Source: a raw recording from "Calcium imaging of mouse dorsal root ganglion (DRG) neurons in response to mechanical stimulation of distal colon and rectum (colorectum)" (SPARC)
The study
The authors harvest mouse colorectum with its spinal nerves and attached DRGs (T12 to S1), keep them in warm Krebs solution, and stimulate the colorectum mechanically and then chemically, to characterize the sensitivity of its sensory neurons and map where they lie across ganglia.

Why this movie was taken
It is one of many recordings, and nobody chose it for what it shows. It films the L5 ganglion of mouse 20201009 (saline group), live ex vivo, widefield. VGLUT2 sensory neurons express GCaMP6f (brighter when calcium rises). The stimulus, read from the file name, is graded colorectal distension (steps from 15 to 60 mmHg); onset times are not recorded. Only a small share of a ganglion's neurons serve the colon. Left panel: fluorescence as deposited, reduced in size. Right panel: same field, aligned, each spot's rise over its baseline relative to its surroundings (black none, white 7%), lightly smoothed; it hides field-wide changes, and focus shifts, movement or debris can light it up. Rings or crescents there are probably dust. 175 frames, one kept in 7 of 1225, so brief events can be missed; no time stamps (complete recordings last about 30 to 35 s). Scale not recorded.

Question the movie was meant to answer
Do any neurons in this ganglion change their calcium signal during colorectal distension, and if so which, when and for how long?

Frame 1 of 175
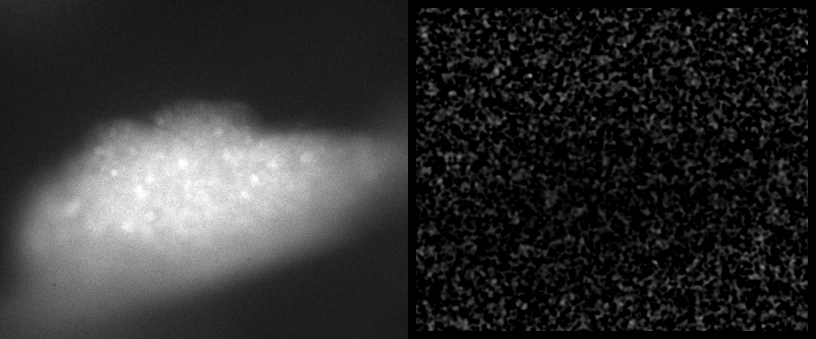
The L5 dorsal root ganglion houses the cell bodies of sensory neurons whose axons run out to skin, muscle and viscera and centrally into the spinal cord. Most, including nearly all nociceptors, are glutamatergic, so the VGLUT2-driven GCaMP6f should report from much of the population. Stretching the colorectum opens mechanically gated channels in afferent endings; if the endings reach threshold, spikes travel up the nerve and can invade the soma, where voltage-gated channels admit calcium and GCaMP6f brightens. The graded steps from 15 to 60 mmHg therefore test which somata belong to colonic afferents and, in principle, at what pressure they are recruited. Mouse colonic afferents are known to concentrate mainly in thoracolumbar and L6–S1 ganglia, so few or no responders would be unsurprising at L5.

For now the ganglion looks quiet. Its body glows diffusely, mostly from overlapping out-of-focus neurons, with a scattering of brighter round somata across the upper part. Their steady brightness may reflect more indicator, higher resting calcium or better focus, so it does not mark them as active. The relative-change map holds only fine grain, weaker over the bright tissue than over the dark bath, as expected of camera noise; no soma-sized rise stands out.

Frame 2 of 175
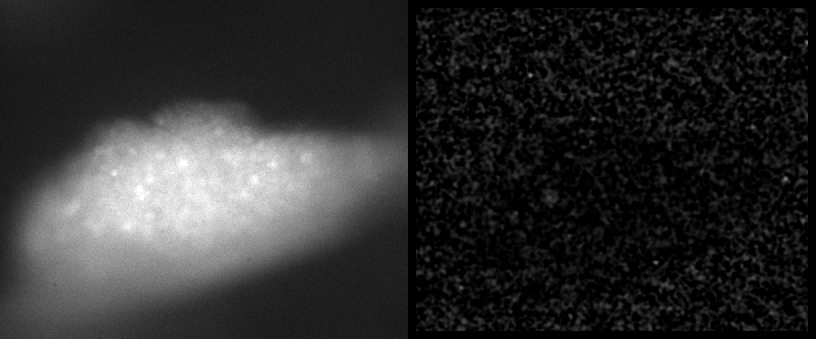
The ganglion is still mostly quiet, with one possible exception. A faint, soma-sized patch stands out in the relative-change map in the left-central part of the ganglion, centred not on the brightest soma there but on a dimmer one that touches it. In the raw view that dimmer cell is about 1% brighter than its surroundings would predict, close to the noise. If this is real, the neuron holds a little extra calcium, perhaps because a few spikes have reached its cell body. A colonic afferent could do this, but so could a spontaneously firing neuron or one serving another tissue. The patch is barely above the grain, and a slight focus change could mimic it, so it counts only as a candidate until it persists or grows.

The other somata hold their brightness, so no broad recruitment is visible. The sharper specks elsewhere are smaller than cell bodies, and some lie over the bath where there are no neurons, so they are unlikely to report calcium.

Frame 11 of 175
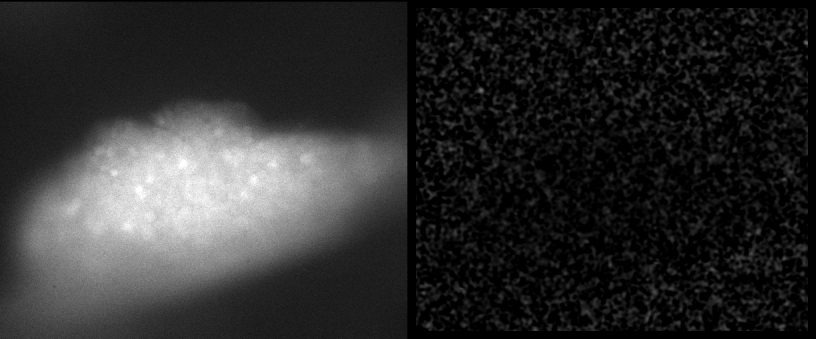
The ganglion stays quiet, and the one candidate neuron does not develop into a responder. The faint patch over it sinks into the grain by about frame 6 and does not return, while the cell settles about 1% lower against its surroundings. If these frames span the usual 30 to 35 s, the patch lasted about a second. In other DRG recordings GCaMP6f returns to baseline one to two seconds after a spike [PMC6513768], so the tail of a small transient is possible. However, the whole tissue also dims slightly and loses a little sharpness, so settling focus fits equally well. My suggestion that calcium entry was beginning therefore lacks support.

Late in the interval, from about frame 9, the ganglion begins a very small shift that opens a thin empty strip at the upper edge of the raw view. Colonic pressure pulling on the attached nerve could do this: other distension recordings in this series shift at the same frame. No soma brightens with it, so if this is the first, gentlest step, it has recruited no focused neuron yet.

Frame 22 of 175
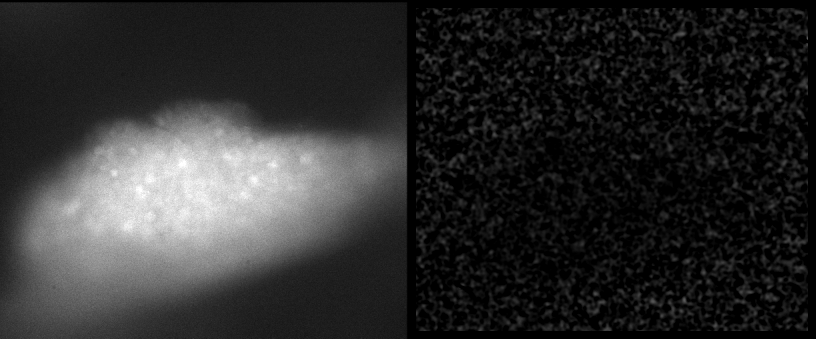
The ganglion's neurons remain quiet, with no soma admitting enough calcium to stand out. Across this interval, about two seconds if the recording has the usual length, the relative-change map holds only grain that reshuffles from frame to frame, and nothing cell-sized persists over the tissue.

The small shift of the ganglion grows slightly and then holds. The same small hold appears at the same frames in other distension recordings of this series, so it probably marks the first, lowest pressure step, although the pressure itself was not recorded. In the raw view the bright somata, including the earlier candidate, look slightly softer and dimmer, and so does the tissue around them. Calcium falling back to rest could dim one cell, but the whole ganglion fading together fits a small focus change or bleaching better.

If this is the step near 15 mmHg, the silence means that no focused neuron is a clearly active low-threshold stretch afferent. Deeper cells could respond unseen beneath the diffuse glow.

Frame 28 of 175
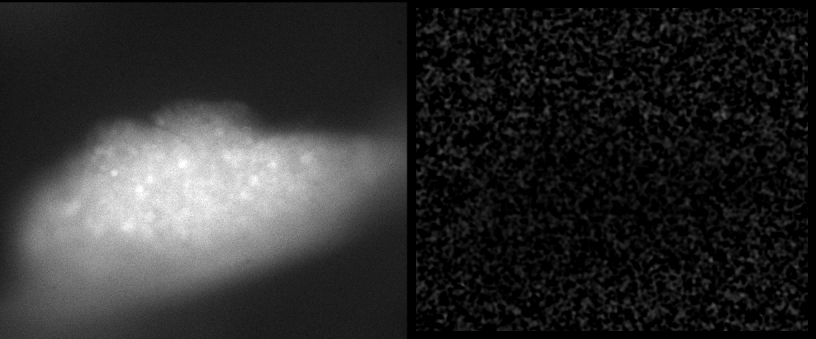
The ganglion's neurons stay quiet: no soma shows a rise in GCaMP6f that persists from one frame to the next. The one slightly brighter smudge in the relative-change map appears only at the end of the interval and lies over the bath just beyond the ganglion's upper edge, where there are no cell bodies, so it is most likely noise. The bright somata, including the early candidate, keep their places and broadly their brightness.

The ganglion still holds its small shift, so the probable first pressure step is continuing. An afferent firing a sustained train should add up calcium across several of these frames: in other DRG recordings, transients begin to summate above about one spike every two seconds [PMC6513768]. Skipped frames alone are therefore unlikely to hide such a train in a focused soma. The same work notes that colonic afferents near threshold fire only a few spikes over seconds, so isolated spikes, or neurons deep in the ganglion, could still go undetected.

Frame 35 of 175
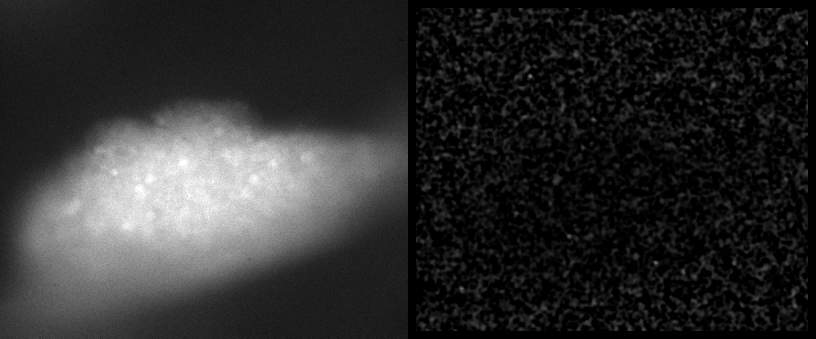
The ganglion slips back to its starting position, and its neurons still show no convincing calcium response. At about frame 32 the thin strip along the upper edge closes. Pinpoint rises then appear in the relative-change map over bath and ganglion alike, at places where they also lay in the opening frames. They are much smaller than somata, and the same fixed pattern appears in recordings of other ganglia, so they are dust or camera spots against which the tissue moves, not neuronal calcium.

The shift held for about 23 kept frames, or four to five seconds if the recording has the usual length. Earlier experiments on this preparation used five-second pressure steps [PMC6513768], so this is probably the first step ending. Bath flow cannot be excluded.

In the last frames a faint smudge sits over one of the bright left-central somata, a different cell from the early candidate. Its raw brightness barely changes, so refocusing or noise is more likely than spiking. The other somata show no sustained rise, during the shift or at its release.

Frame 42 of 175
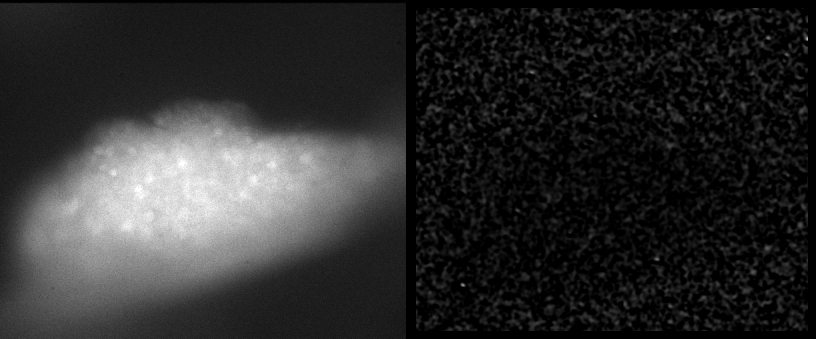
The early candidate neuron shows a second faint rise, and shortly afterwards the ganglion shifts again. The smudge seen over its bright neighbour fades, and from about frame 37 a weak patch lies over the candidate itself, lingering for several frames near the noise level and still faintly present at the end. A few spikes could produce such a small GCaMP6f transient. It begins about three frames before the shift, while the ganglion lies in its resting position, so the new pull did not cause it. Its raw change is only about 0.5%, and the ganglion as a whole looks slightly brighter in this position, so a focus change remains a good alternative.

At frames 40 to 41 an empty strip opens along the upper and right edges of the raw view, wider than before, and the pinpoint rises move together by a small step, as fixed dust or camera spots would. Other distension recordings shift at the same frames, so this is probably the second pressure step, pulling harder on the nerve. No other soma brightens persistently as it begins.

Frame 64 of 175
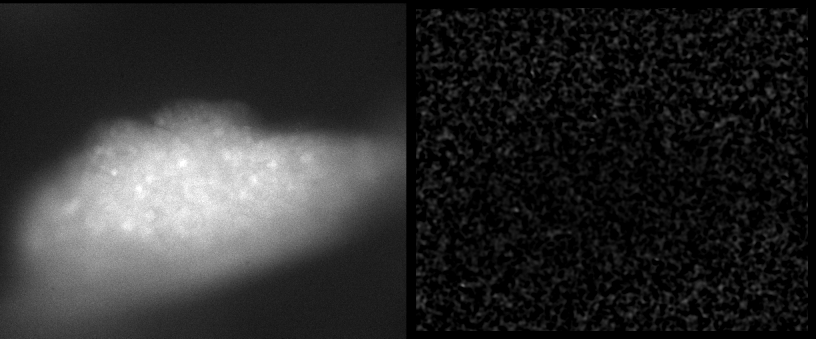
The ganglion stays pulled to its new position for nearly the whole interval, and its neurons remain silent at the level GCaMP6f can report here. The candidate's faint patch sinks into the grain within the first second or so, and no soma-sized rise replaces it over the remaining three seconds, if the recording has the usual length. A neuron driven by a held pressure step should fire repeatedly and accumulate calcium, so this cell gives no sign of being driven now.

The pinpoint rises hold their places until they weaken together in the last frame or two, so the tissue is probably just starting to return. The hold again lasts about 24 kept frames and is larger than the first, as expected if a second, stronger pressure step is acting through the nerve.

In earlier recordings from this preparation about a third of L6 colorectal afferents were low-threshold muscular units, but all seven found at L5 responded only at 30 mmHg or above [PMC6513768]. Silence at the lower pressures would therefore be ordinary here. If this is the second step, it also shows no clear high-threshold unit in focus.

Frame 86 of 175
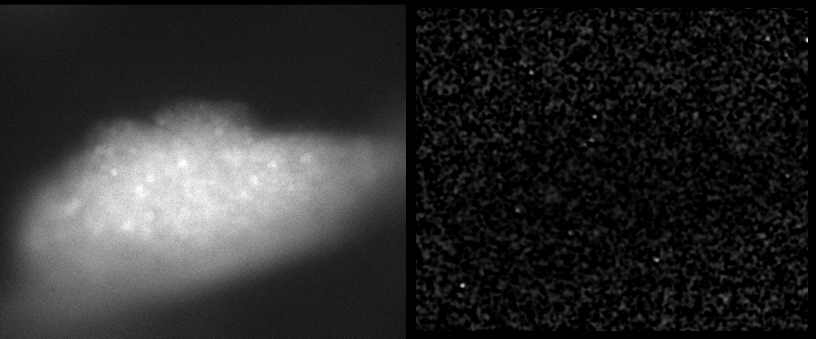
One left-central neuron now gives the clearest calcium transient so far, and it starts as the ganglion is pulled again. The tissue returns to rest at about frame 65, stays there for some eight frames, then shifts further than before at frame 73. At frames 73 to 74 the dimmer soma touching the bright left-central one lights up, peaks by frame 75, declines over about ten frames and is near the grain by frame 86, roughly two to two and a half seconds if the recording has the usual length. Its raw fluorescence rises about 2%, enough to match its bright neighbour for a moment. A rise within about 0.4 seconds and a slower fall suit a short burst of spikes opening somatic calcium channels, followed by clearance of the calcium.

Movement is a weaker explanation than before. The touching neighbour and the other bright somata do not brighten with it, and the cell dims again while the ganglion stays displaced. A local focus change is not excluded.

Other distension recordings shift at the same frame, so a third pressure step probably begins here, near 45 mmHg if the steps follow the protocol used earlier in this preparation [PMC6513768]. A colonic afferent firing briefly at its onset would fit; one such cell, responding once, does not prove it. No other soma shows a comparable rise.

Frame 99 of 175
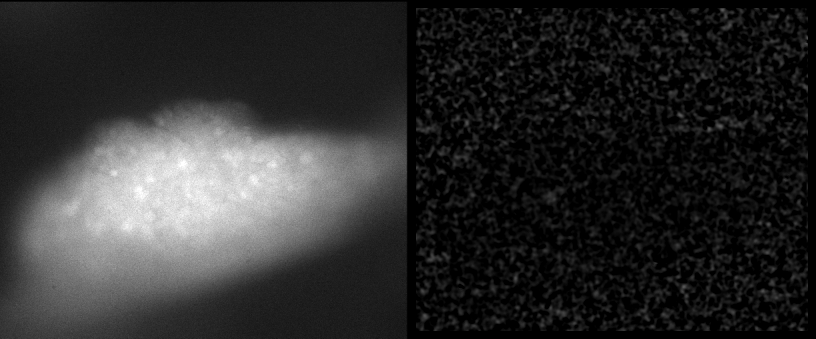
The left-central neuron does not fire again convincingly while the ganglion stays pulled, and then the tissue moves back toward its earlier position. Through most of this interval, about two seconds if the recording has the usual length, no soma holds a clear rise in GCaMP6f, so the candidate's calcium had recovered before the probable pressure step ended. That would suit an afferent that fires mainly at the onset of stretch, rather than one that discharges throughout.

The pinpoint rises weaken together from frame 97 and vanish by the last frame, while the empty strip along the upper edge narrows, as expected if the pull on the nerve is released and fixed dust or camera spots realign. The hold lasted about 25 kept frames, close to five seconds.

In that last frame a faint smudge returns over the same candidate soma, with a streak along the ganglion's upper right edge where no somata stand out. A few spikes could produce the smudge, but so could refocusing as the tissue returns: a similar faint rise was seen in this cell the last time but one that the ganglion lay at rest.

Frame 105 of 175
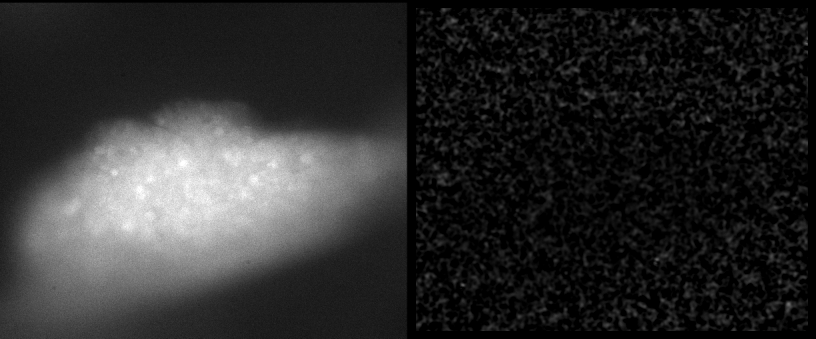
The left-central neuron's faint rise outlasts the single frame noted before, but it is weaker than the transient at the start of the last pull. The patch stays over the same soma for about three frames, then lingers just above the grain to the end of the interval, about one second if the recording has the usual length. A few spikes whose calcium is slowly cleared could produce it.

The patch persists while the pinpoint rises are essentially absent, so a sideways shift did not draw it. The ganglion is back near its resting position, however, and looks very slightly brighter as a whole, so a focus change is at least as likely here. If the pressure has just been released, this would be firing after the step rather than during it.

Small, short rises look more like sparse firing than the sustained discharge expected of many stretch afferents during a held pressure. At the very end a few weak pinpoints reappear and the empty strip widens slightly, so another shift is beginning. No other soma shows a persistent rise.

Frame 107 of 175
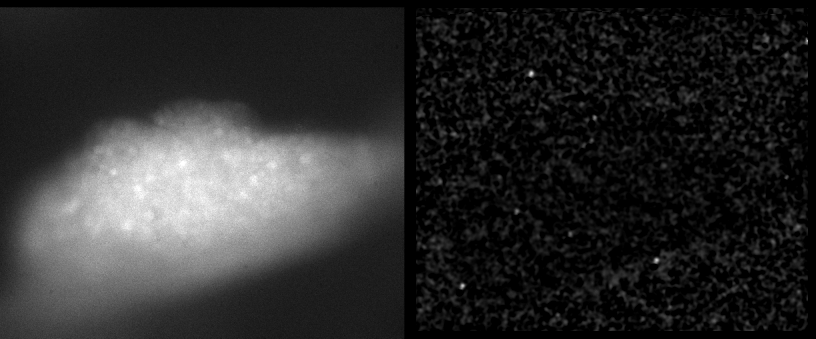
The ganglion is pulled abruptly again, further than at any time so far, and no neuron shows a calcium rise with it. Between one kept frame and the next, about 0.2 seconds if the recording has the usual length, the empty strip along the upper edge widens to nearly twice its previous width, and the pinpoint rises return together over tissue and bath and then strengthen. Some bright somata also look softer, so the tissue may have moved slightly in depth as well. Each shift has been larger than the one before, and other distension recordings in this series jump at the same frame. This is therefore probably the fourth and highest pressure step pulling on the attached nerve, about 60 mmHg if the file's range was completed.

The left-central soma, which rose at the onset of the previous shift, only fades from its weak residual patch. Its rise therefore does not follow every pull, which modestly favours real calcium entry earlier over a movement artefact, though a different focus change could still explain it. A faint haze along the ganglion's lower edge, where no somata stand out, is probably the moving tissue border.

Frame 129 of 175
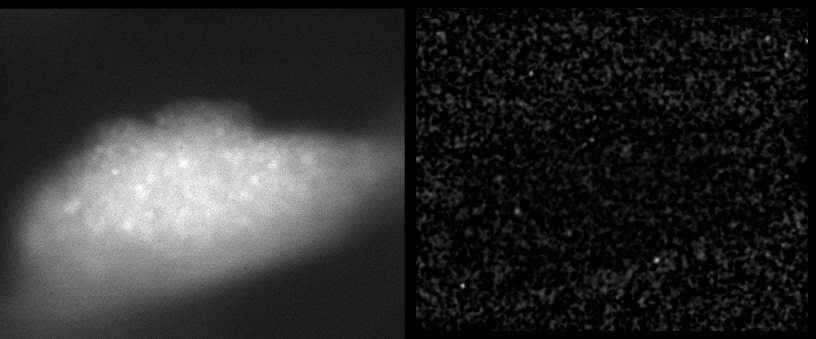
The ganglion holds its largest displacement throughout this stretch, about four seconds if the recording has the usual length, and no neuron responds. The pinpoint rises keep their places over tissue and bath, and the haze along the ganglion's lower edge stays with them; both weaken only slightly by the last frame. That the haze accompanies the displacement, without any somata under it, supports my reading of it as a moving border rather than calcium in cells.

If this is the highest pressure step, a slowly adapting stretch afferent firing throughout should have built up somatic calcium, yet the focused somata, including the left-central candidate, remain within the grain. In earlier recordings from this preparation, high-threshold muscular afferents responded at each of the noxious pressures, 30, 45 and 60 mmHg [PMC6513768]. A cell that rose once at the third step and not at the fourth fits that pattern poorly. It could be desensitised or moved out of focus by the larger pull, or its earlier spikes could have been spontaneous.

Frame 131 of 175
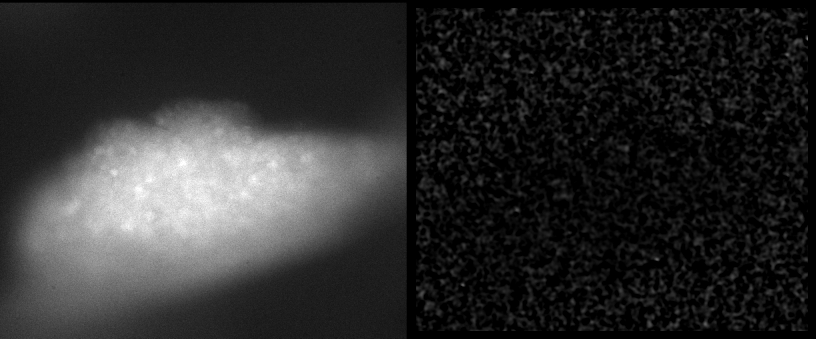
The ganglion slides most of the way back toward its earlier position, and no neuron shows a clear calcium response as it does. The pinpoint rises weaken step by step over two kept frames, about 0.4 seconds if the recording has the usual length, while the empty strip along the upper edge narrows to a quarter of its width. The displacement was held for about 24 kept frames, or four to five seconds, and then quickly released. That matches the earlier holds, and other distension recordings release at the same frame, so the last pressure step has probably just ended.

In the last frame a very faint smudge lies beside the left-central pair of somata, but not on the candidate, whose signal stays within the grain. It is no stronger than other blots on the map. The candidate showed a weak patch after the previous release but shows none so far after this larger one, so release by itself does not reliably produce it.

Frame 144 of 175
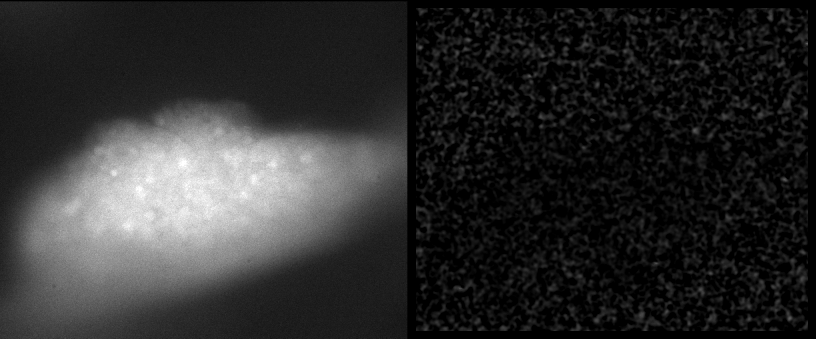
The ganglion has settled near its starting position, and its neurons are quiet. For about two and a half seconds, if the recording has the usual length, no soma holds a rise in GCaMP6f, and the left-central candidate stays at the bottom of its range. A weak spot near the ganglion's upper right edge appears only in the last frame and is no stronger than the grain.

The pinpoint rises fade and then stay essentially absent, and the bright somata look slightly crisper, as expected if the tissue has also returned close to its earlier focus. The colon is probably relaxed again after its fourth distension. A sustained after-discharge in a focused neuron should be easier to see here than during the pull, so its absence argues against lasting firing once the pressure is released, although sparse spikes or deep cells could be missed. The candidate brightened faintly in some earlier rest periods but not in this one, so lying at rest is not by itself enough to make it look active.

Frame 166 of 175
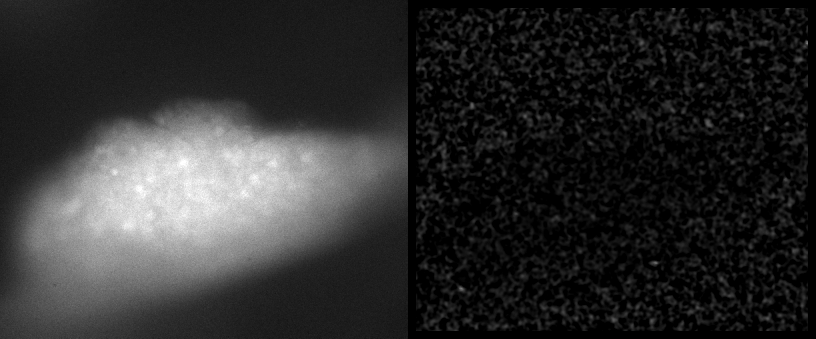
The ganglion's neurons stay quiet for about another four seconds, if the recording has the usual length. No soma, including the left-central candidate, holds a rise in GCaMP6f above the grain. The tissue is nearly still for most of this stretch, with no new pull like the four before, so this is probably the relaxed state after the last distension. It serves as a baseline: a focused neuron firing steadily should have built up visible calcium, whereas isolated spikes or deep cells could still be missed.

Near the end, around frames 161 to 163, a faint streak appears along the ganglion's upper right edge while the tissue slips by a very small amount and blurs for a moment; the candidate soma dims rather than brightens. A few weak pinpoint rises follow over the tissue margin and the bath. None is soma-shaped. This small slip runs slightly past the resting position instead of along the direction of the earlier pulls, so it looks like slight drift or bath movement rather than another pressure step.

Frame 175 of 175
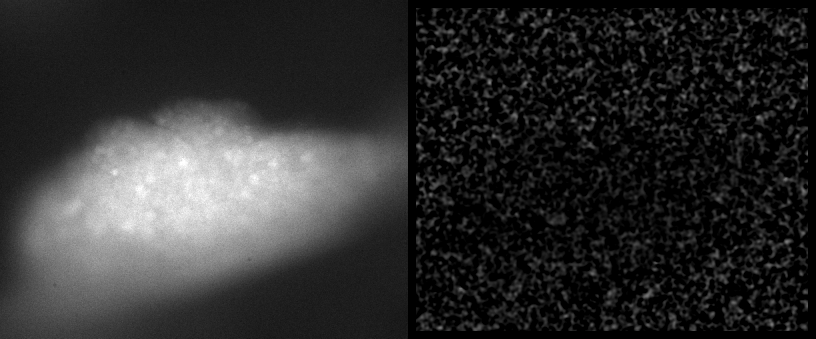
The ganglion's neurons finish the recording quiet, with no soma holding a rise in GCaMP6f over the last two seconds or so, if the recording has the usual length. The tissue stays very slightly off its resting place and a little soft for most of this stretch, but no larger pull develops. In the final frame a faint smudge lies over the lower-left somata, but the grain strengthens across the whole map at that moment, probably because smoothing has fewer frames to draw on at the end, and nothing follows to test it.

Across the movie, only one left-central neuron is a plausible responder. Its one clear transient began with the third of four stepwise shifts of the ganglion, which probably mark the four pressure steps. Its fainter rises, in the opening frames and between shifts, could be sparse spiking or refocusing, and it did not answer the fourth shift. No focused neuron shows the lasting calcium load expected of steady firing to a held stretch. That fits few colonic afferents at L5, but the pressure record is missing and deep cells go unseen.

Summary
The L5 ganglion holds sensory cell bodies that would report colorectal stretch only if spikes from mechanosensitive endings invaded the soma and opened calcium channels, brightening GCaMP6f. Times assume 30–35 s in total. Most focused neurons stayed at a steady baseline throughout.

The ganglion was displaced four times, each time further than before: about frames 9–31, 40–64, 73–97 and 106–129. Each hold lasted about 23–25 kept frames (four to five seconds), with some eight frames of rest between. The same timetable appears in a second recording at this level in the same mouse and in an S1 distension recording from another mouse, and a shear recording shows no such shifts. Earlier work with this preparation used five-second steps of 15, 30, 45 and 60 mmHg [PMC6513768]. The shifts therefore probably mark the pressure steps, pulling on the ganglion through its nerve.

One left-central neuron, a dim soma touching a brighter one, gave a single clear transient. It began with the third shift at frames 73–74 (about 12.5–15 s), peaked by frame 75 at about 2% in raw fluorescence, and was near baseline by frame 86, two to two and a half seconds later. The same cell showed fainter rises at frames 1–5, 37–46 and 99–105, all while the ganglion lay at or near rest, where refocusing is a strong alternative.

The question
The movie answers this in part. One neuron plausibly changed its calcium during distension: the left-central cell, at the onset of the probable third step (near 45 mmHg), for about two seconds. Its touching neighbour and the other bright somata did not change with it, and it recovered while the ganglion was still displaced, so movement alone explains it poorly. It is still one small event. The cell did not respond at the first or second step, nor at the fourth, and nothing comparable was seen at its expected place in the other recording at this level, where the focus differs.

No focused soma showed a lasting rise during any of the four holds. This argues against strong, sustained responders among focused cells, but not against sparse firing, deeper responders or events lost between kept frames. It fits earlier counts, in which only 7 of 791 colorectal afferents lay at L5, all of them high-threshold [PMC6513768]. Pressure was not recorded, so the step times remain an inference.

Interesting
1. The ganglion's movement may serve as a built-in record of the stimulus: it steps, holds and releases four times with growing size. I am confident of the movement and its shared timing, and fairly confident of the cause. Recording pressure alongside ganglion position, then slackening or pinning the nerve, would test it.

2. The largest displacement evoked no widespread calcium rise. Isolated DRG somata can carry mechanically activated currents when pressed directly [PMC12379057], so these tugs may fall below their threshold, or sheath and glia may cushion them. I am moderately confident for focused neurons, less so for deep ones or for uniform changes, which the map hides. Controlled nerve pulls with a calcium-insensitive reference label would test it.

3. The left-central neuron may be a high-threshold colonic afferent that fires briefly at stretch onset, but its silence at the fourth step fits poorly with such units responding at every noxious pressure. It may instead be desensitised, out of focus under the larger pull, spontaneously active or serving another tissue. Confidence is low. Repeated distensions at full frame rate, with retrograde tracing from the colon, would separate these; blocking sodium channels should abolish spike-driven rises but not movement artefacts.

